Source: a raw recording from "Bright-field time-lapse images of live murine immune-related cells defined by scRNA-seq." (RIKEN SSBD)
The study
The depositors filmed single live mouse cells in bright field, then isolated each with an automated cell picker and assigned its type by single-cell RNA sequencing. One set covers three cell lines (T cell, leukemia, hematopoietic progenitor); the other covers primary peripheral blood mononuclear cells (CD4+ T, CD8+ T and B cells).

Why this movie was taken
It is one recording of many in a collection pairing label-free movies with sequencing-defined cell types; it was not chosen for a particular event. The central cell is a primary blood B cell. No treatment, stimulus or control is recorded; medium, temperature and substrate are unknown. Nikon Ti2-E inverted microscope, 20x objective, one focal plane, greyscale transmitted light; brightness is optical contrast and depends on focus, not a reporter. 30 frames, 1 min apart, 0 to 29 min. The field is a 32 x 32 µm crop, enlarged 4x (0.08 µm per pixel as shown), with fixed contrast and no averaging. The crop appears re-centred on the cell in each frame (inferred), so travel cannot be measured. Any other cell in view is of unknown type.

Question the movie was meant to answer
What do the outline, size, internal texture and optical contrast of this B cell look like over 29 min, and do any of them change?

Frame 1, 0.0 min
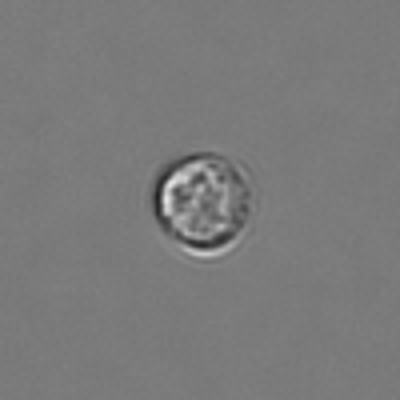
The system is a single primary mouse B cell from blood, a lymphocyte that normally circulates in a quiescent state. Such a cell is mostly nucleus, with condensed chromatin and a thin shell of cytoplasm holding a few mitochondria and other organelles. Beneath the membrane, an actin cortex tethered by ERM proteins and tensioned by myosin keeps a suspended lymphocyte round. In other work, chemokine or antigen-receptor signals remodel this cortex, so B cells polarise, crawl or spread. No stimulus is recorded here, so the movie asks whether the cell's shape, size and interior hold steady or change by themselves over 29 min.

At the start the cell is rounded and unpolarised, about 7.5 µm across, within the range expected of a small resting lymphocyte. Its edge is smooth and continuous, with no lamellipodium, uropod or blebs, which suggests an intact membrane and an evenly tensioned cortex. The coarse mottling filling most of the cell probably comes largely from clumped chromatin, with organelles above and below it contributing. On one flank a wider, smoother crescent with small dark granules separates this mottled region from the edge; it is probably cytoplasm beside an off-centre nucleus, although uneven focus or tilt could exaggerate the asymmetry. No neighbouring cell touches it, and one frame cannot establish viability or motility.

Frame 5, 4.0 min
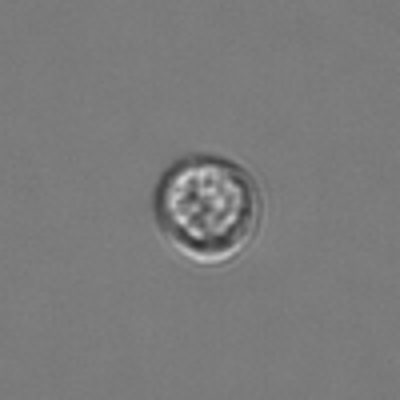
The B cell stays rounded and keeps roughly the same size, but its interior does not hold one arrangement. Its outline becomes slightly angular at 1 min, with a pale, smooth margin beside the mottled core, then a little oval at 2 min, and is round again by 3 min. That margin could be a brief, shallow bulge of cytoplasm where the cortex yielded, but a tilted or defocused edge would look similar, and no protrusion persists.

The granule-bearing crescent also fails to stay put: similar dark granules lie near the opposite flank at 2 min, and by 4 min the mottled core is more evenly surrounded. The simplest reading is that the loosely held cell rolls or tilts, presenting its off-centre nucleus from different angles, though organelle movement or nuclear turning inside the cell could contribute. The first note's crescent therefore marks no stable polarity. Chromatin reorganisation need not be invoked for the changing mottling, since focus and orientation alter it too.

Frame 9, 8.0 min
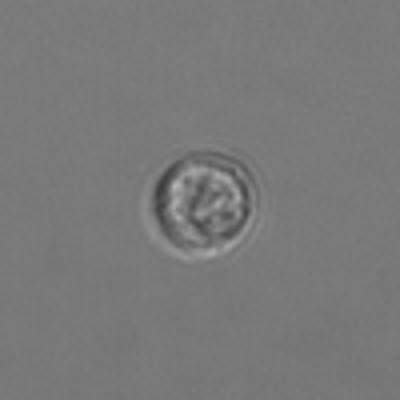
The B cell keeps its rounded, unpolarised form and a diameter near 7.5 µm, so nothing here suggests sustained swelling, shrinkage, spreading or crawling. Its cortex still appears to hold the cell together, despite a shallow notch in the dark inner margin at 6 min and a less distinct stretch of edge at 7 min.

The interior keeps rearranging within a minute. Separate clumps persist through 6 min, then give way to streaks and an oblique dark band by 8 min. A turning cell could bring a fold or indentation of the nucleus into view, but focus probably contributes, since contrast also falls. Wholesale chromatin remodelling is not needed to explain such quick changes.

At 7 min a smooth, pale body about 1.5 µm across lies just inside the edge, beside the notch's earlier position. It could be a vacuole, a small bleb seen from above or cytoplasm beside the nucleus; it is not distinct at 8 min, so it cannot be called a lasting structure.

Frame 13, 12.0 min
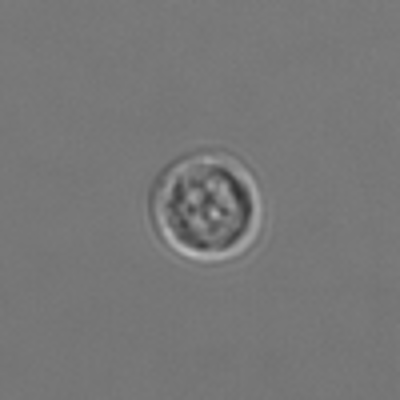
The B cell remains round and unpolarised, with no sustained protrusion, spreading or net size change, so its cortex probably still carries fairly even tension. By 12 min a bright rim encircles a slightly smaller-looking dark boundary; because focus can turn a dark edge bright, this is not evidence of shrinkage or a thicker cytoplasm.

The interior keeps changing its view. At 9 min a granular crescent lies outside the dark inner arc on one flank, resembling the asymmetry at the start, yet the core is more evenly surrounded by 12 min. The return of such a crescent fits an off-centre nucleus in a rolling or tilting cell, although focus remains an alternative. The oblique band at 8 min has likewise given way to separate spots, so it was not a lasting nuclear fold in this view. A compact, high-contrast granule near the edge at 11 min could be a vesicle or another organelle, but it cannot be followed to 12 min.

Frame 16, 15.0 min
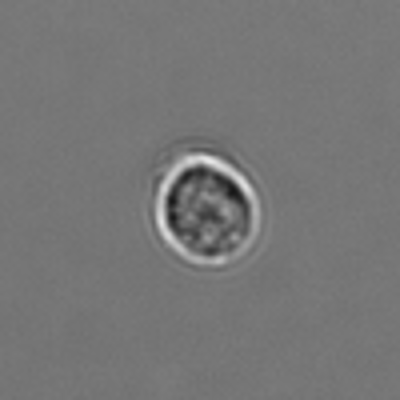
The B cell departs mildly from roundness, so its cortex is either yielding unevenly or turning a slightly non-spherical body into view. It is slightly angular at 13 min and broadly oval at 14 min; by 15 min it measures about 8.4 by 7.3 µm along a different axis, with one flank flattened beside a blunt corner. Uneven actomyosin tension could pull a flank straight within a minute, and rolling could reorient the long axis. Focus explains the brighter rim better than any cortical change, but it does not readily create a corner. This revives the outline change at 1 min, so "evenly tensioned" was probably too strong.

At 15 min a faint, irregular fringe also reaches about 1.7 µm beyond the rim around the blunt corner, on the side away from the flattened flank. It could be a thin ruffle or low bleb lying out of focus, although distorted diffraction at the corner might mimic one. It does not make a clear lamellipodium or uropod, so the cell cannot be called polarised.

Inside, a pale arc parallel to one edge at 13 min, perhaps cytoplasm bordering the nucleus, is gone by 14 min, and a dark central patch appears at 15 min.

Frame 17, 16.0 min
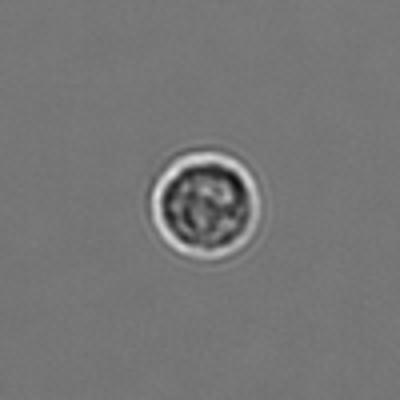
The B cell is nearly circular again within a minute, so the flattened flank and blunt corner at 15 min were a passing departure from roundness, not the start of polarisation or crawling. The faint fringe beside the corner is gone too. The long axis shortens by about 0.4 µm while the short axis widens by a similar amount, so the projected area hardly changes. Cortical tension rounding the cell after a local contraction or yielding eased would do this. Simply tipping an elongated cell toward end-on should instead have shrunk its profile, although a body with three unequal axes could turn to look rounder, and one-minute sampling cannot separate these. The broader bright rim indicates a focus shift, so no volume change can be inferred.

The interior is again rearranged: the dark central patch gives way to a curved pale region near one flank, with dark streaks across from it. Rolling could bring different chromatin clumps, nuclear indentations or overlying organelles into view, and focus would sharpen some of them. The slight waviness of the dark inner margin cannot be assigned to either the nucleus or the cortex.

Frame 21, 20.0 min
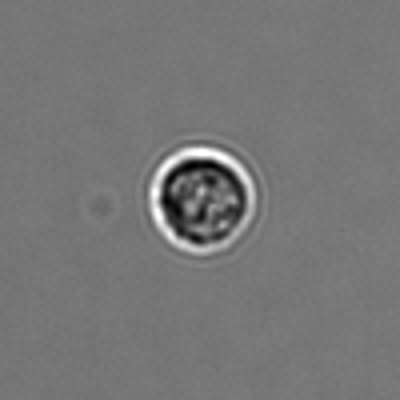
The B cell leaves roundness again and recovers, so the distortion at 15 min was one of a recurring set of small, reversible shape changes. At 17 min it is polygonal, with a blunt corner. By 18 min its longer axis has changed direction, and at 19 and 20 min it is nearly round. Shifting actomyosin tension in the cortex could do this, as could a slightly irregular cell tumbling. No front or rear persists, and size shows no trend.

Inside, a dark central patch with curved bands at 17 min becomes a dark wedge between two pale areas at 18 min, then scattered spots. The wedge might be a nuclear indentation turned into view. The stronger contrast at 20 min is probably focus rather than chromatin condensing.

A faint, out-of-focus body, perhaps a platelet or cell fragment, lies near the cell at 19 min and on another side at 20 min. If it is one body, Brownian motion or flow could carry it that far; it does not touch the cell.

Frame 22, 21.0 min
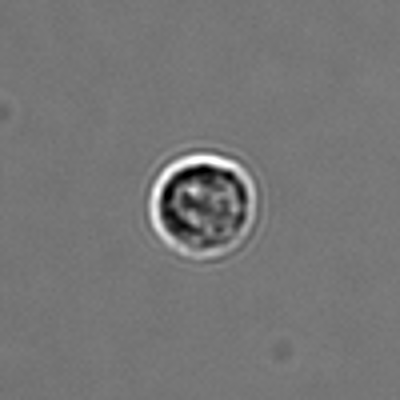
The B cell stays close to round, but one shoulder now has a shallow flat stretch ending in a blunt corner, a milder version of the distortions at 15 and 17 min. A local pull or yielding of the actomyosin cortex could make it, as could an irregular part of the surface turning into profile. The rest of the edge is smooth, nothing extends outward, and the diameter is unchanged within frame-to-frame variation, so the cell shows no sign of polarising or swelling.

Inside, the scattered spots give way to a dark central patch beside a small bright spot, with a pale band separating the patch from a thick dark crescent on one flank. An off-centre or indented nucleus seen from a new angle would explain this, though focus could contribute.

Two faint bodies now lie well away from the cell. One sits where the body at 20 min would be after another step of about 11 µm in nearly the same direction; the other has appeared on the side from which the first came. Brownian steps of a micrometre-sized body could be that long, but the repeated direction fits better with fluid moving past the cell, or the cell travelling through the fluid. Either could roll a loosely held lymphocyte.

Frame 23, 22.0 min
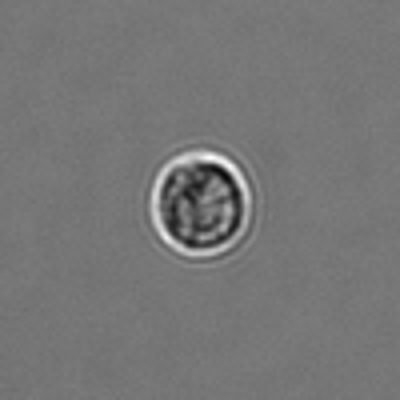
The B cell has lost the flat shoulder and blunt corner within a minute and is now smooth and very slightly oval, so that distortion was again reversible and did not lead to polarisation. The cortex could have relaxed and rounded the surface, or an irregular patch could have turned out of profile. The cell looks slightly narrower along one axis, but the bright rim has also dimmed, so a small focus shift prevents reading this as volume loss.

Inside, a band with small pale spots now lies along one flank, outside a curved dark inner boundary, while the opposite flank has a continuous dark margin. This resembles the granular crescents at 0 and 9 min and fits cytoplasm with organelles beside an off-centre nucleus that has turned back into side view. The dark central patch has given way to branching streaks, possibly nuclear folds or chromatin clumps.

Both faint bodies are gone from view. If they kept drifting as between 19 and 21 min, the first has left the field and the second has reached the cell's edge, where the bright rim could hide it. No contact is visible, but a small body passing over or under the cell cannot be excluded.

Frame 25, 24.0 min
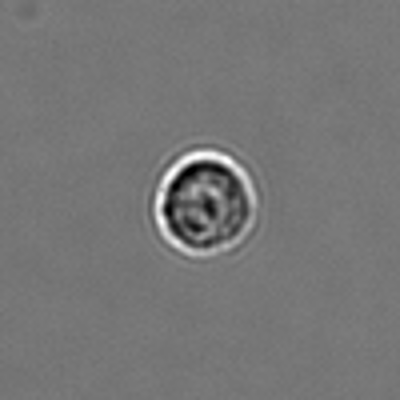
The B cell probably rolled again, since its granule-bearing band appears on one flank, is lost from profile and then appears on nearly the opposite flank. At 22 min the band lies outside the curved inner boundary; at 23 min a thick dark margin surrounds the core almost evenly; by 24 min a similar band with small pale spots lies on the other side. An off-centre nucleus would give this sequence if the cytoplasm beside it passed above or below the nucleus at 23 min. Organelles moving within the cytoplasm are less likely to shift the whole asymmetry, but one-minute sampling cannot exclude them, and focus may add to the changing margin.

A faint body reappears beside the cell at 23 min, beyond the flank toward which the earlier ones drifted, and lies about 13 µm further along a similar course at 24 min. It could be the second body from 21 min after passing the cell. The shared direction supports steady movement of fluid relative to the cell, which could supply the turning force.

The outline becomes faintly polygonal at 23 min and stays slightly irregular at 24 min, with a flattened stretch beside the band. This fits either a small cortical deformation or an irregular surface turning into profile. Size is essentially unchanged, and no front, rear or lasting protrusion forms. At 24 min two dark internal patches, perhaps chromatin clumps or nuclear folds, come into view.

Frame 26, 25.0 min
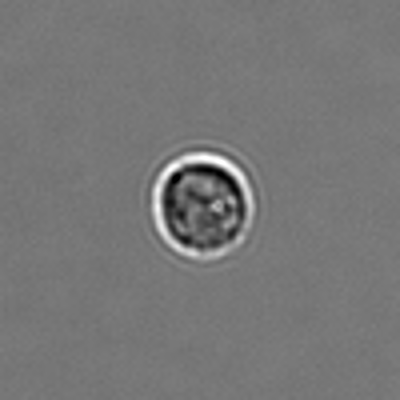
The B cell has probably tilted again. The granule-bearing band that bordered one flank at 24 min is no longer a separate zone, and a more continuous dark margin now runs along that side. A small cluster of bright spots lies in the same half of the cell, the brightest about 0.9 µm from the centre and others about 2.3 µm out, toward that flank. They could be vesicles, lipid droplets or other refractile organelles brought over or under the nucleus as the cell turned, but continuity with the band's pale spots cannot be shown, and organelle movement or a focus shift could also contribute.

The two dark patches have given way to an oblique streak that ends near the cluster, so neither patch was a lasting chromatin feature in this view. The streak might be a shallow nuclear fold.

The outline is smoothly rounded, with only a slight irregularity remaining low on the band's former flank. Size is unchanged within frame-to-frame variation, and no protrusion or polarity appears.

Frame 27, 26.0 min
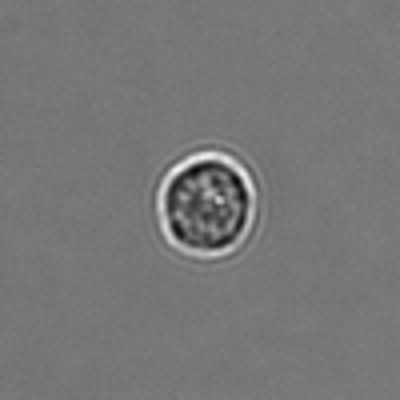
The B cell becomes faintly polygonal again, with a flatter shoulder and blunt corners on opposite flanks, another small deformation of the kind seen at 15, 17 and 21 min. The actomyosin cortex may be pulling or yielding unevenly, or an irregular surface may have turned into profile. Size is unchanged within frame-to-frame variation, and no protrusion or front forms.

Inside, the oblique streak gives way to many small pale and dark spots across the core, ringed by a fairly even dark margin, so the streak was no lasting nuclear fold in this view. One compact bright spot lies only about 0.5 µm from the brightest part of the 25 min cluster, measured relative to the cell. It could be the same vesicle or lipid droplet, but the texture around it matches the 25 min view no better than views many minutes apart do. The closeness may therefore be chance, or the cell may have turned about an axis near the spot, or the spot may have stayed in place while focus and organelle movement changed the rest. It does not show that the cell turned little.

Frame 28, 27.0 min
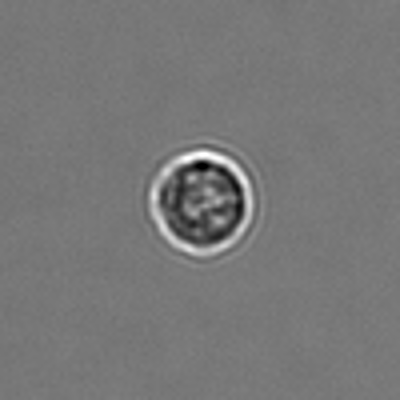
The B cell has probably rolled or tilted, because a crescent again separates its mottled core from the edge on one flank. A pale arc lies between the outer margin and a curved dark inner boundary there, where the margin was a single dark line at 26 min. Cytoplasm beside an off-centre nucleus turned into side view would give this, as at 22 and 24 min, though focus may contribute. The compact bright spot is no longer distinct, so it cannot serve as a lasting marker of orientation.

The outline stays faintly polygonal, but its blunt corners now lie elsewhere. One of them sits above a very dark patch just inside the edge; corners at least as sharp, beside the crescent and opposite the patch, have no such patch. The cortex may be pulling unevenly at new places, or an irregular surface may have turned. The patch could be dense cytoplasm, a nuclear lobe close to the membrane or stronger refraction, and the corner alone does not explain it. Size is essentially unchanged, and no protrusion forms.

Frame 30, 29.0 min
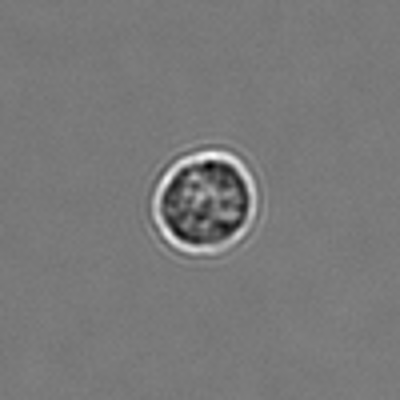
The B cell probably keeps turning while its surface deforms slightly. At 28 min the outline is a little oval, and a granule-bearing zone widens on the flank that held the pale arc at 27 min, opposite a thick dark margin. That fits cytoplasm beside an off-centre nucleus. The rim is faintly indented where this zone meets the core. By 29 min the zone is lost in fairly even mottling, through further turning or a focus shift.

A blunt corner and flattened shoulder also return at 29 min, with a small dark spot about 1.5 µm along the edge from the corner. Dark spots and corners do not keep to one pairing: the very dark spot at 25 min lay under a smooth part of the edge. The spots may therefore be dense cytoplasm or nuclear lobes near the membrane as readily as refraction.

Over 29 min the cell shows no net size change and no lasting protrusion or polarity. Its outline and interior fluctuate reversibly, consistent with a loosely held, unpolarised lymphocyte, though shape alone cannot prove quiescence or viability.

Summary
A resting B cell is largely nucleus, wrapped in thin cytoplasm and held round by an actomyosin cortex linked to the membrane. This cell starts rounded and about 7.5 µm across, with a granule-bearing crescent beside its mottled core, probably cytoplasm next to an off-centre nucleus. Similar crescents return at 9, 22, 24 and 27 to 28 min on changing flanks, with more even views at 12, 23 and 29 min. Rolling or tilting of a loosely held cell explains this most simply, though focus shifts and organelle movement may contribute. Faint bodies between 19 and 24 min pass the cell in one general direction at about 11 to 13 µm per minute, so fluid moves relative to the cell and could turn it. The outline also departs slightly from roundness at 1, 13 to 15, 17 to 18, 21, 23 to 24 and 26 to 29 min. The earlier departures reverse within minutes; the movie ends before the last can. Uneven cortical tension or an irregular surface turning into profile could cause them. A faint fringe at 15 min may be a brief ruffle or low bleb, but no lasting protrusion or front forms, no contact is visible, and the cell neither swells nor shrinks detectably.

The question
The movie answers this partly. It clearly shows a small, nearly round B cell whose size has no net trend, although focus limits measurement to small changes. Its outline does change, mildly and repeatedly: about 8.4 by 7.3 µm at 15 min becomes 8.0 by 7.7 µm at 16 min, and blunt corners return at 21 and 29 min. Its internal texture changes almost every minute, from the crescent and coarse mottling at 0 min to spots at 12 min, a bright cluster at 25 min and even mottling at 29 min. On average, views a minute apart resemble each other hardly more than views many minutes apart, even allowing for rotation in the image plane. Contrast changes too: a mainly dark edge at 0 min becomes a bright rim by 12 min, stronger at 21 min. That probably reflects the cell's height relative to focus. The edge then stays bright to 29 min while the interior keeps changing, so that large focus drift is not the whole cause; turning out of the plane, smaller focus shifts and true rearrangement cannot be separated in one focal plane. Of two other blood B cells filmed the same way, one also stays round and one repeatedly extends small protrusions, so this quiet outline is not a signature of all B cells.

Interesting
1. The B cell repeatedly forms blunt corners and flat shoulders without polarising (15, 17, 21, 26 and 29 min). The cortex may fluctuate actively, or a fixed irregularity may turn into view. Recovery from 15 to 16 min at nearly constant projected area mildly favours real deformation. I am confident of the shape changes, not their cause. Faster imaging with a live actin label, with and without blebbistatin, would test it.

2. The B cell's cytoplasm seems concentrated on one side of its nucleus, so a non-migrating cell may keep an internal axis while its body turns. Confidence is moderate for the asymmetry and low for a stable axis. Three-dimensional imaging of nucleus, centrosome and mitochondria, in free and gently immobilised cells, would separate turning from organelle movement.

3. Small bodies drift past the B cell along a shared course, so a slow current, or travel of the cell itself, may drive its turning. Confidence is moderate for the shared direction and low for the link to turning, since Brownian rotation might also suffice. Tracer beads in an uncropped field, with the cell's rotation followed in three dimensions, would test it.

